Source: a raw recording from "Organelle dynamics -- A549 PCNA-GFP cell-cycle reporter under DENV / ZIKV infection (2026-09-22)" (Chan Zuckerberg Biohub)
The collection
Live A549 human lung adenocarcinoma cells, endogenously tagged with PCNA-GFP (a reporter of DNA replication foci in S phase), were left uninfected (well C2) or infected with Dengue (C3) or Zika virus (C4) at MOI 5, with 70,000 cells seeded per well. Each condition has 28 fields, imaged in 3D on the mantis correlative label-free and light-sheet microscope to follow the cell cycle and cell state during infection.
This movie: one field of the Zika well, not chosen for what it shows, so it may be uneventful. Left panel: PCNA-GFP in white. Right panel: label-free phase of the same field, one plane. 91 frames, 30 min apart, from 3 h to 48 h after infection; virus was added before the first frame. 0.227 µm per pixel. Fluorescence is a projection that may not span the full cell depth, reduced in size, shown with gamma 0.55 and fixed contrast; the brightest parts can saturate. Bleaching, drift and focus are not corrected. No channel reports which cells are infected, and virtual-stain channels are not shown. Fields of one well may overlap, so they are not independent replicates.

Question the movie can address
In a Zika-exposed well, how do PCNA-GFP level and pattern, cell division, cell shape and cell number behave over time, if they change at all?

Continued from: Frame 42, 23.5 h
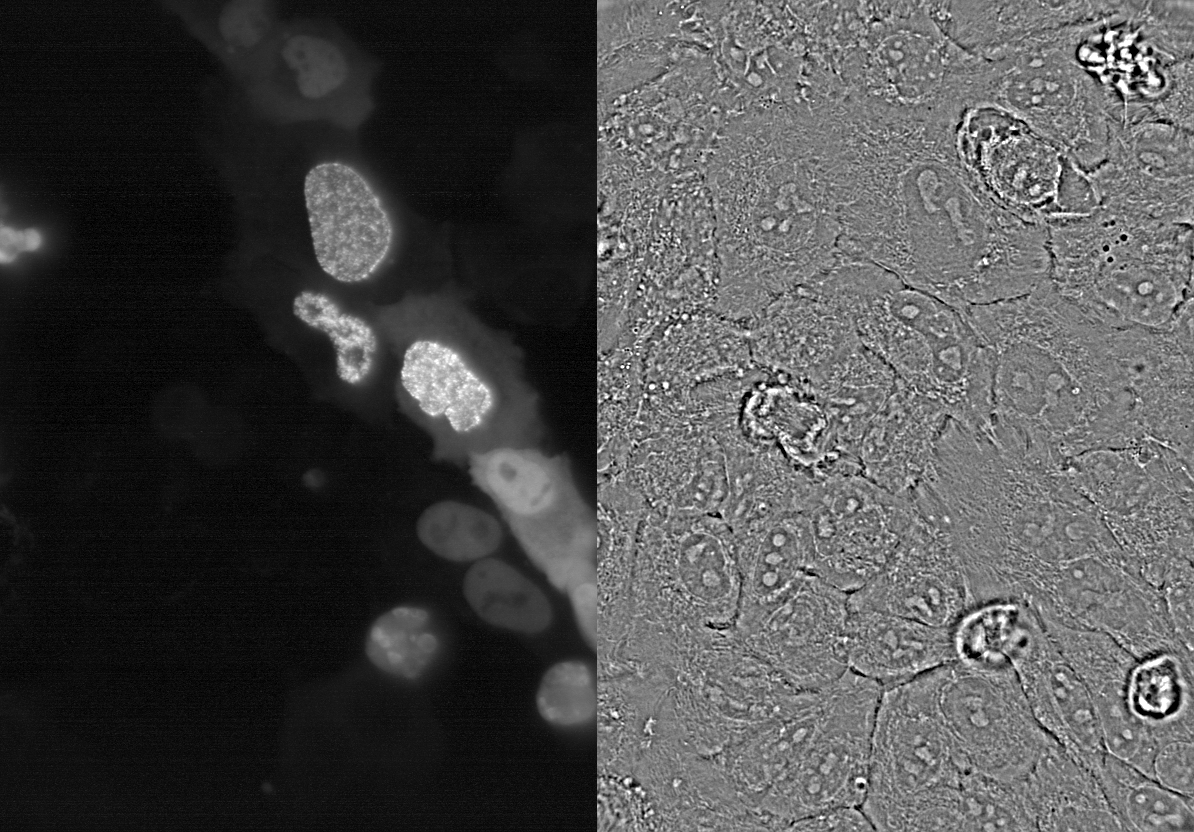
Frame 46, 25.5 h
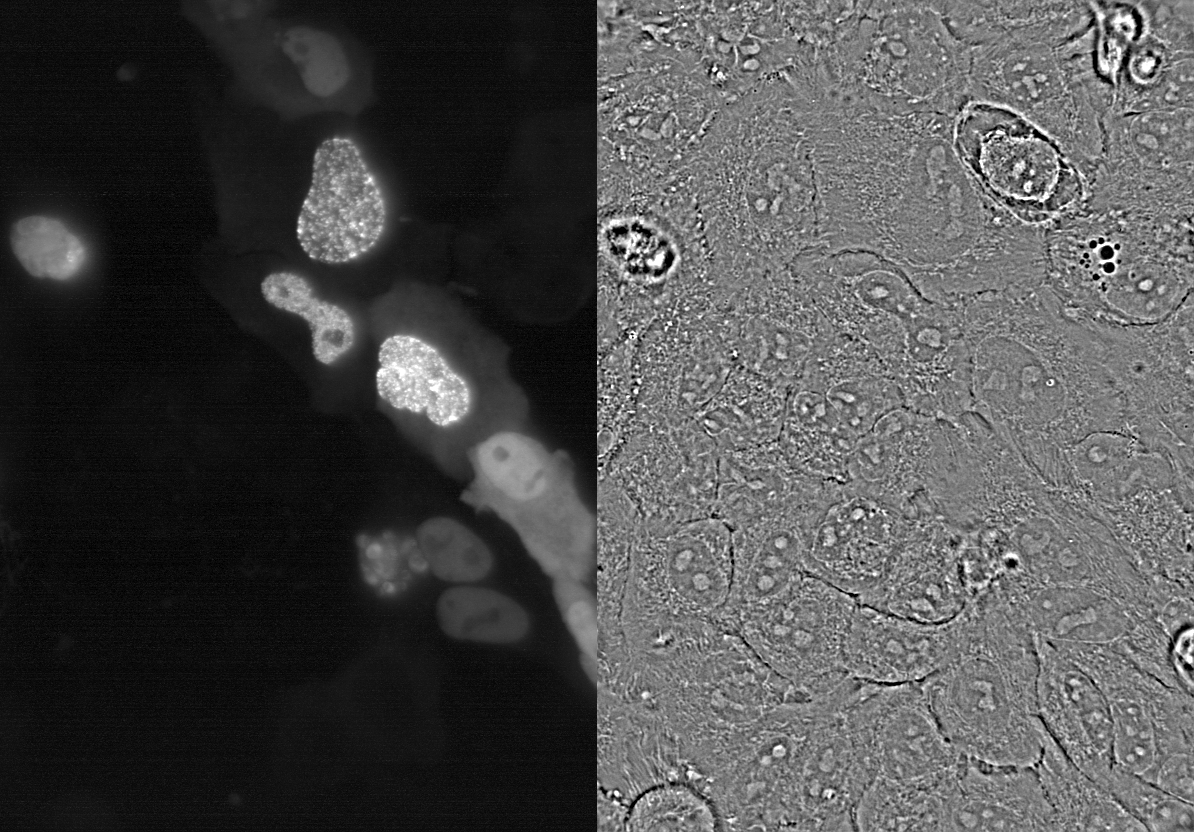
Replication keeps advancing in the tagged cells. The larger paired nucleus, about 11 hours into S, exchanged its dense fine PCNA foci for fewer, brighter, separate ones by 25-25.5 h, so it is probably passing from mid into late S, on a schedule similar to the upper cell's. Its lobed partner's early clumps became finer and more even within about three hours. The visible upper daughter keeps a smooth nucleus, consistent with G1.

The untagged cell that had left metaphase flattened into the sheet by 24 h, and another is round at the lower left by 25.5 h, possibly entering mitosis.

The dead sisters' corpses have parted: one drifted out at the right edge, and the other lost its compact outline at 25 h and broke into loose fragments, probably late membrane breakdown. A rounded PCNA-bright body entered from the left edge, probably a detached corpse.

Below the granular upper-right cell, a flat neighbour enlarged a few tiny vesicles into a cluster. Their contrast is opposite to that of the dense nucleoli, suggesting fluid vacuoles. Zika is known to induce vacuoles, but similar clusters of round vesicles also form in uninfected fields of the same experiment, so endocytic uptake or culture stress would explain them as well.

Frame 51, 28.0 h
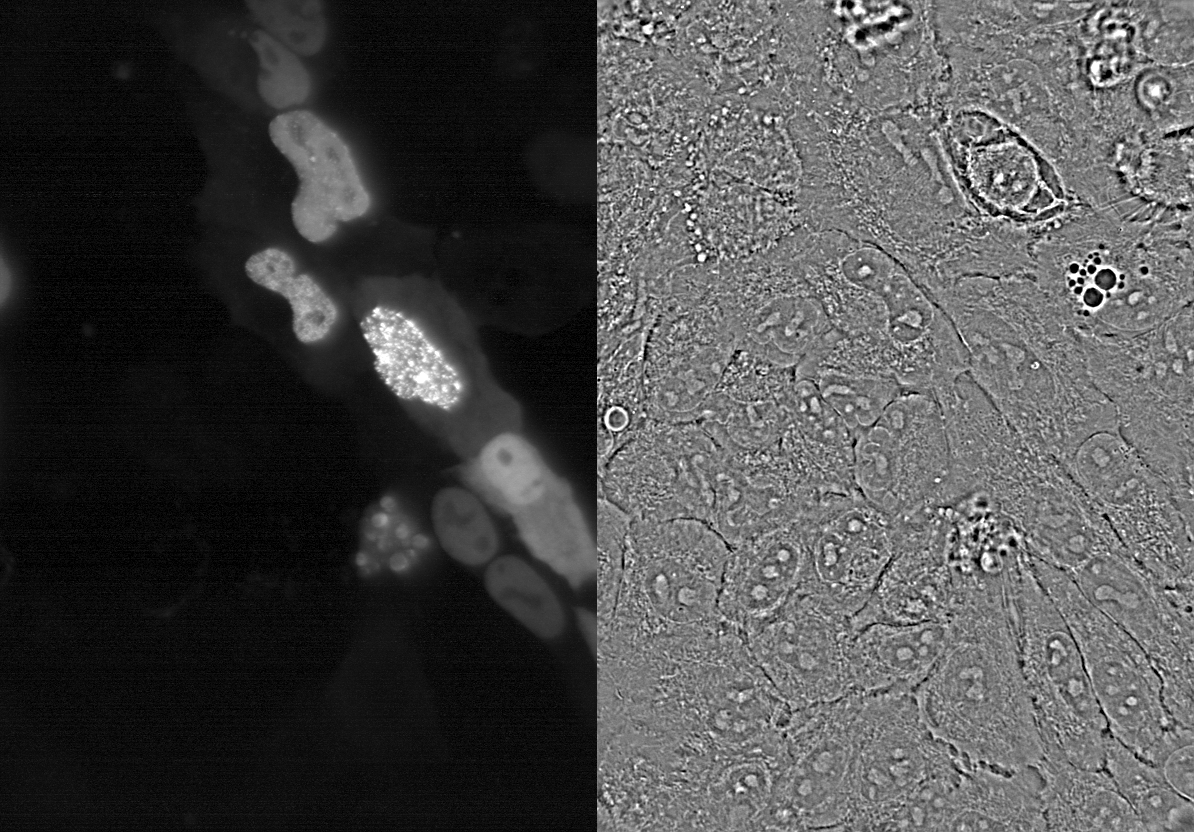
The larger of the paired nuclei finished replicating and is now in G2. Its separate late-S foci were still numerous at 26 h, had mostly gone by 26.5 h, and only one or two spots remain at 28 h in a smooth nucleus, as the last clamps are unloaded. Having entered S near 14.5 h, it took about 12 h, like the upper cell, so there is no sign of a stalled S phase. The right-hand lobed nucleus, about 12.5 h into S, now concentrates PCNA in fewer, brighter clumps, probably late S, while the small lobed partner keeps fine foci. The upper daughters, two nuclei now in view, stay smooth, as in G1.

At the upper left, an untagged cell formed a blebbing hourglass at 27.5 h and had flattened by 28 h, probably cytokinesis.

The flat neighbour's vacuoles multiplied and the largest grew, perhaps by fusion or fluid uptake, yet its nucleus looks intact. The granular cell above also keeps its nucleus as the pockets around it widen. Neither change identifies infection.

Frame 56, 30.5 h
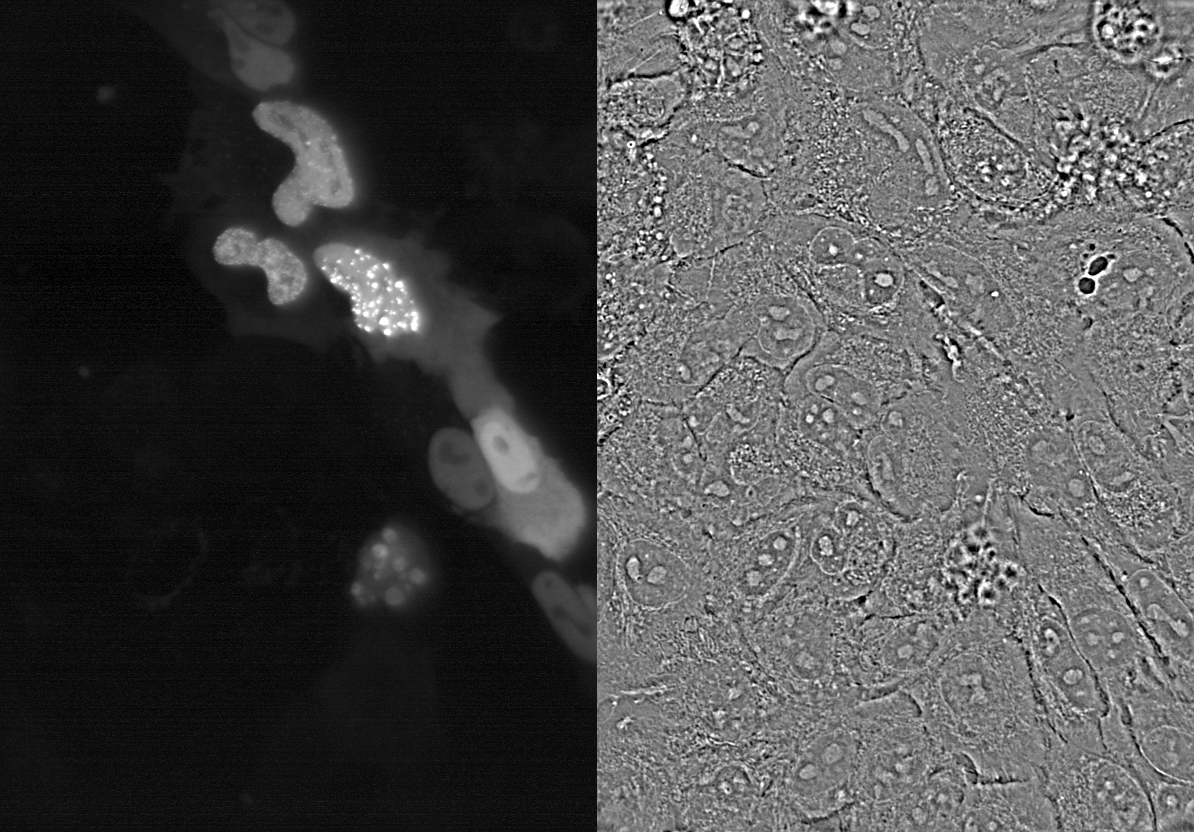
Replication in the right-hand lobed nucleus is drawing to a close. Its crowded bright PCNA clumps persisted to 29.5 h, then thinned by 30-30.5 h into separate large foci over a smooth nucleoplasmic pool, as fewer late-replicating domains remain active. At about 15 h into S, it is slower than the two roughly 12-hour cells, but still progressing. The larger paired nucleus remains in G2 with a few small spots, already about four hours after losing most foci and longer than earlier G2s. It may be delayed, though cells vary. Its small partner keeps fine foci.

The vacuolated flat cell lost most small vacuoles by 30 h and retains only a few misshapen ones, suggesting fusion or emptying. The granular cell above lost its clear pockets by 28.5 h and flattened with nucleoli intact, so my reading of progressive vacuolation was wrong; both changes are largely reversible.

Blebbing masses appeared at the upper left by 30 h and upper right by 30.5 h, probably new deaths, with cause unknown.

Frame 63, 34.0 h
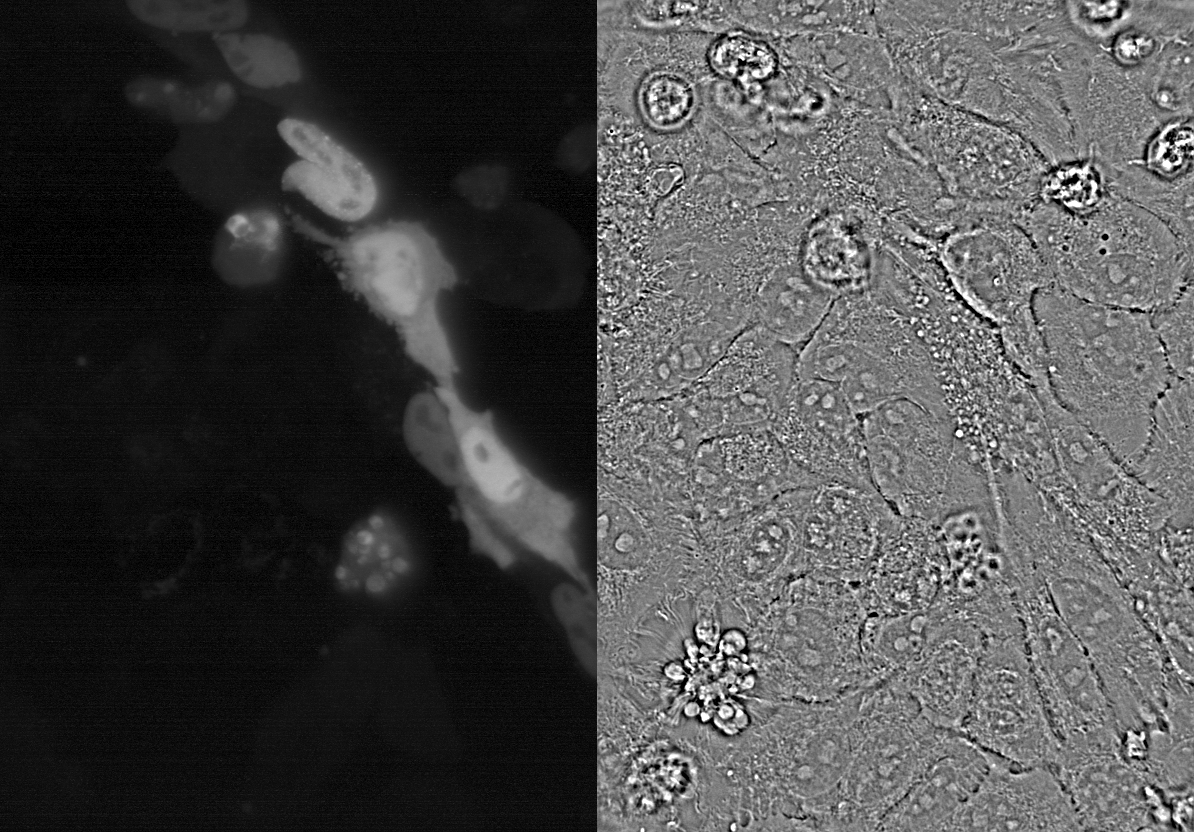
Death is now overtaking tagged cells in S phase and soon after it. The small lobed nucleus still carried fine PCNA foci at 32 h, but by 33 h its cell had collapsed into a blebbing cluster with bright condensed lumps, probably apoptosis, roughly ten hours into S and before finishing replication.

The right-hand lobed nucleus lost its large foci abruptly between 30.5 and 31 h, so its clamps were unloaded and the pool turned smooth. This looks like the end of S, though replication shutting down early is possible. From 33 h PCNA spread into its cytoplasm while the cell retracted, leaving ragged fibres. A nuclear outline and nucleoli persist, so the envelope has not clearly broken down; about two to three hours after its foci vanished, a slow approach to mitosis or a leaking envelope before death would both fit.

The larger paired nucleus remains smooth with few spots, about 7.5 h after losing most foci, supporting a G2 delay.

Untagged cells form new blebbing masses at lower left and elsewhere, yet one low-expressing cell divided around 33.5 h and was respreading by 34 h. Deaths are becoming more frequent; virus is plausible but unproven.

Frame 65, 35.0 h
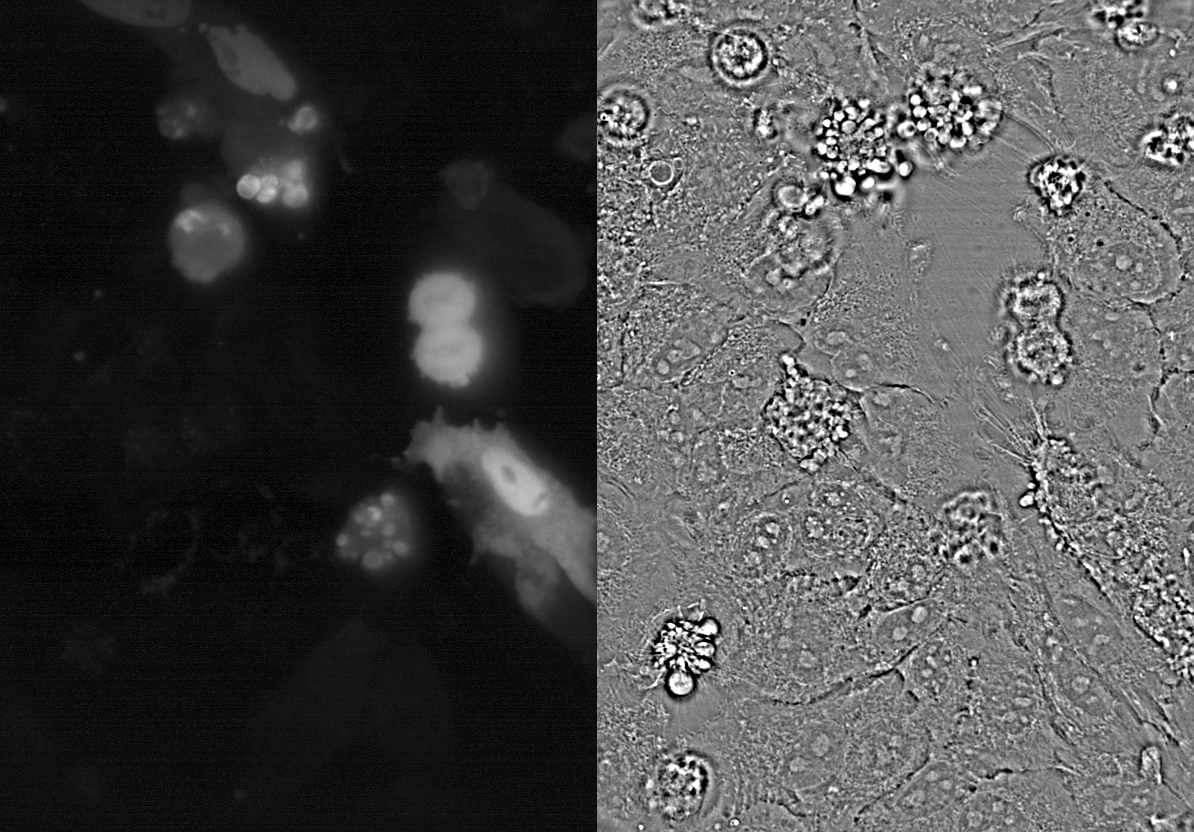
The right-hand lobed cell has divided, so the earlier spread of PCNA and retraction were probably a slow approach to mitosis. By 34.5 h it was rounded, with the clamp throughout and retraction fibres behind. At 35 h two joined, rounded daughters each carry a faint dark bar where chromatin excludes PCNA, indicating late anaphase or telophase. Its S phase was therefore probably complete.

The larger paired nucleus never divided. It crumpled by 34.5 h and by 35 h its cell was a blebbing cluster with bright PCNA lumps, probably apoptosis from a prolonged G2 of about eight hours.

Two untagged neighbours also collapsed into blebs by 35 h. A granular, elongated cell pulled back toward the lower right, so bare substrate opened in the sheet. The tagged cell there keeps an intact nucleus and the high cytoplasmic PCNA it has had since its own mitosis near 15-15.5 h, so this is not fresh leakage; uninfected daughters can show the same. Deaths cluster locally, but virus remains unproven.

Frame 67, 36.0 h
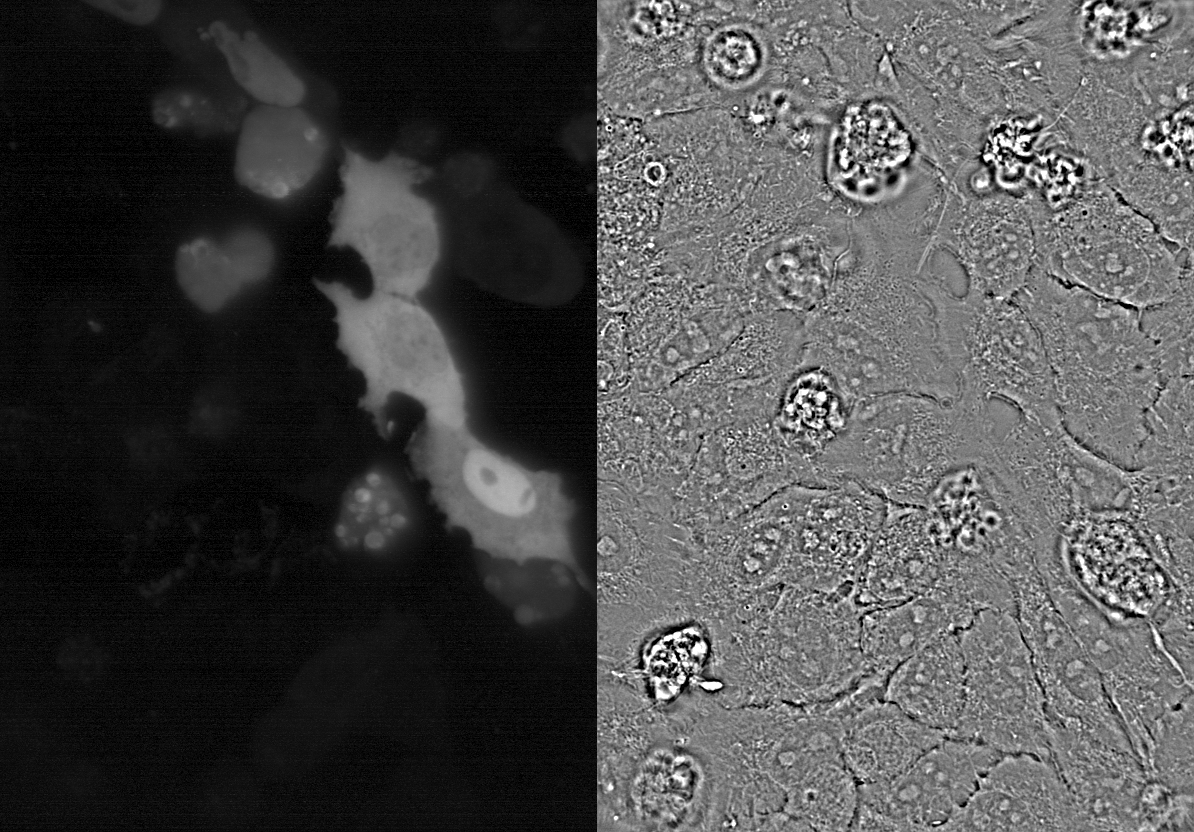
The two daughters have completed separation and returned to interphase shape, confirming that the right-hand lobed cell finished mitosis. By 35.5 h they had respread, each with a rounded nucleus holding only about 0.7 times the PCNA signal of its cytoplasm, because the re-forming envelope initially enclosed PCNA-poor chromatin. By 36 h a thin boundary divides them and nuclear PCNA nearly matches the cytoplasm. That could be the start of import, but simple equilibration would give the same level. Their ragged, advancing edges cover much of the bare substrate left by dying neighbours.

The granular retracting cell and the tagged cell at the lower right are separate. The former, a weak expresser, rounded into a bumpy, vesicle-filled ball by 35.5 h, probably dying, while the tagged cell stays spread with an intact, smooth nucleus and high cytoplasmic PCNA.

The failed G2 cell's bright lumps gave way to a smooth, swollen body with diffuse PCNA by 36 h, suggesting blebs merging as the corpse swells, possibly secondary necrosis. Death and division thus continue side by side, with infection status unknown.

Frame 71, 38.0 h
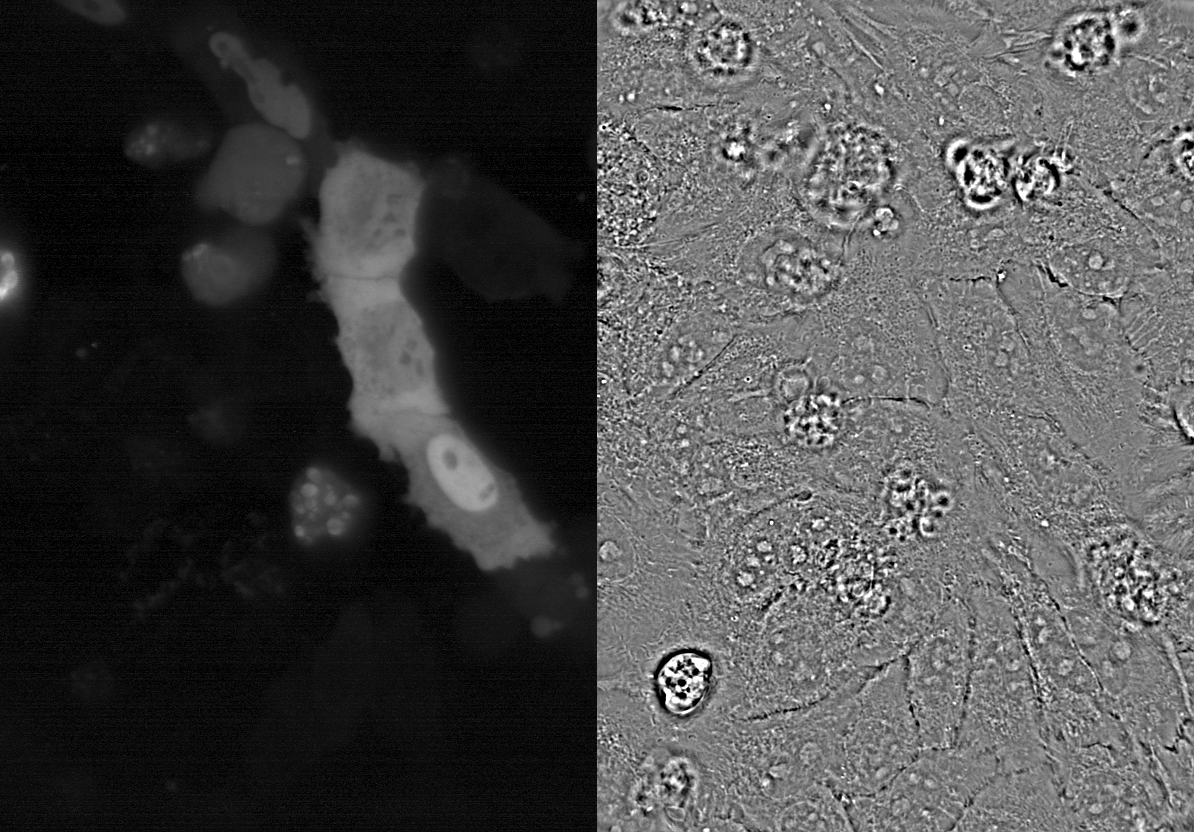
The two new daughters are rebuilding nuclei but failing to refill them with PCNA. They sealed the gaps along their shared edge by 37 h, and nucleoli reappeared as dark patches, yet at 38 h, about three hours after division, nuclear PCNA is still only about 0.8-0.9 of the neighbouring cytoplasm. The daughters born near 8 h and 22 h, and daughters in an uninfected field, held roughly twice as much clamp in the nucleus as in the cytoplasm within about an hour. Slow pore assembly, weak import or a leaky envelope could explain this. In Huh7 cells, Zika and dengue proteases degrade nucleoporins (PMC7354628), but infection is unproven here. The tagged cell below keeps a PCNA-rich nucleus despite its high cytoplasmic signal, without foci.

The swollen corpse of the failed G2 cell and the granular ball at the lower right lost their sharp phase borders by 38 h, suggesting membrane failure. A lower-middle untagged cell rounded at 36.5 h and collapsed into granules by 37 h, probably another death.

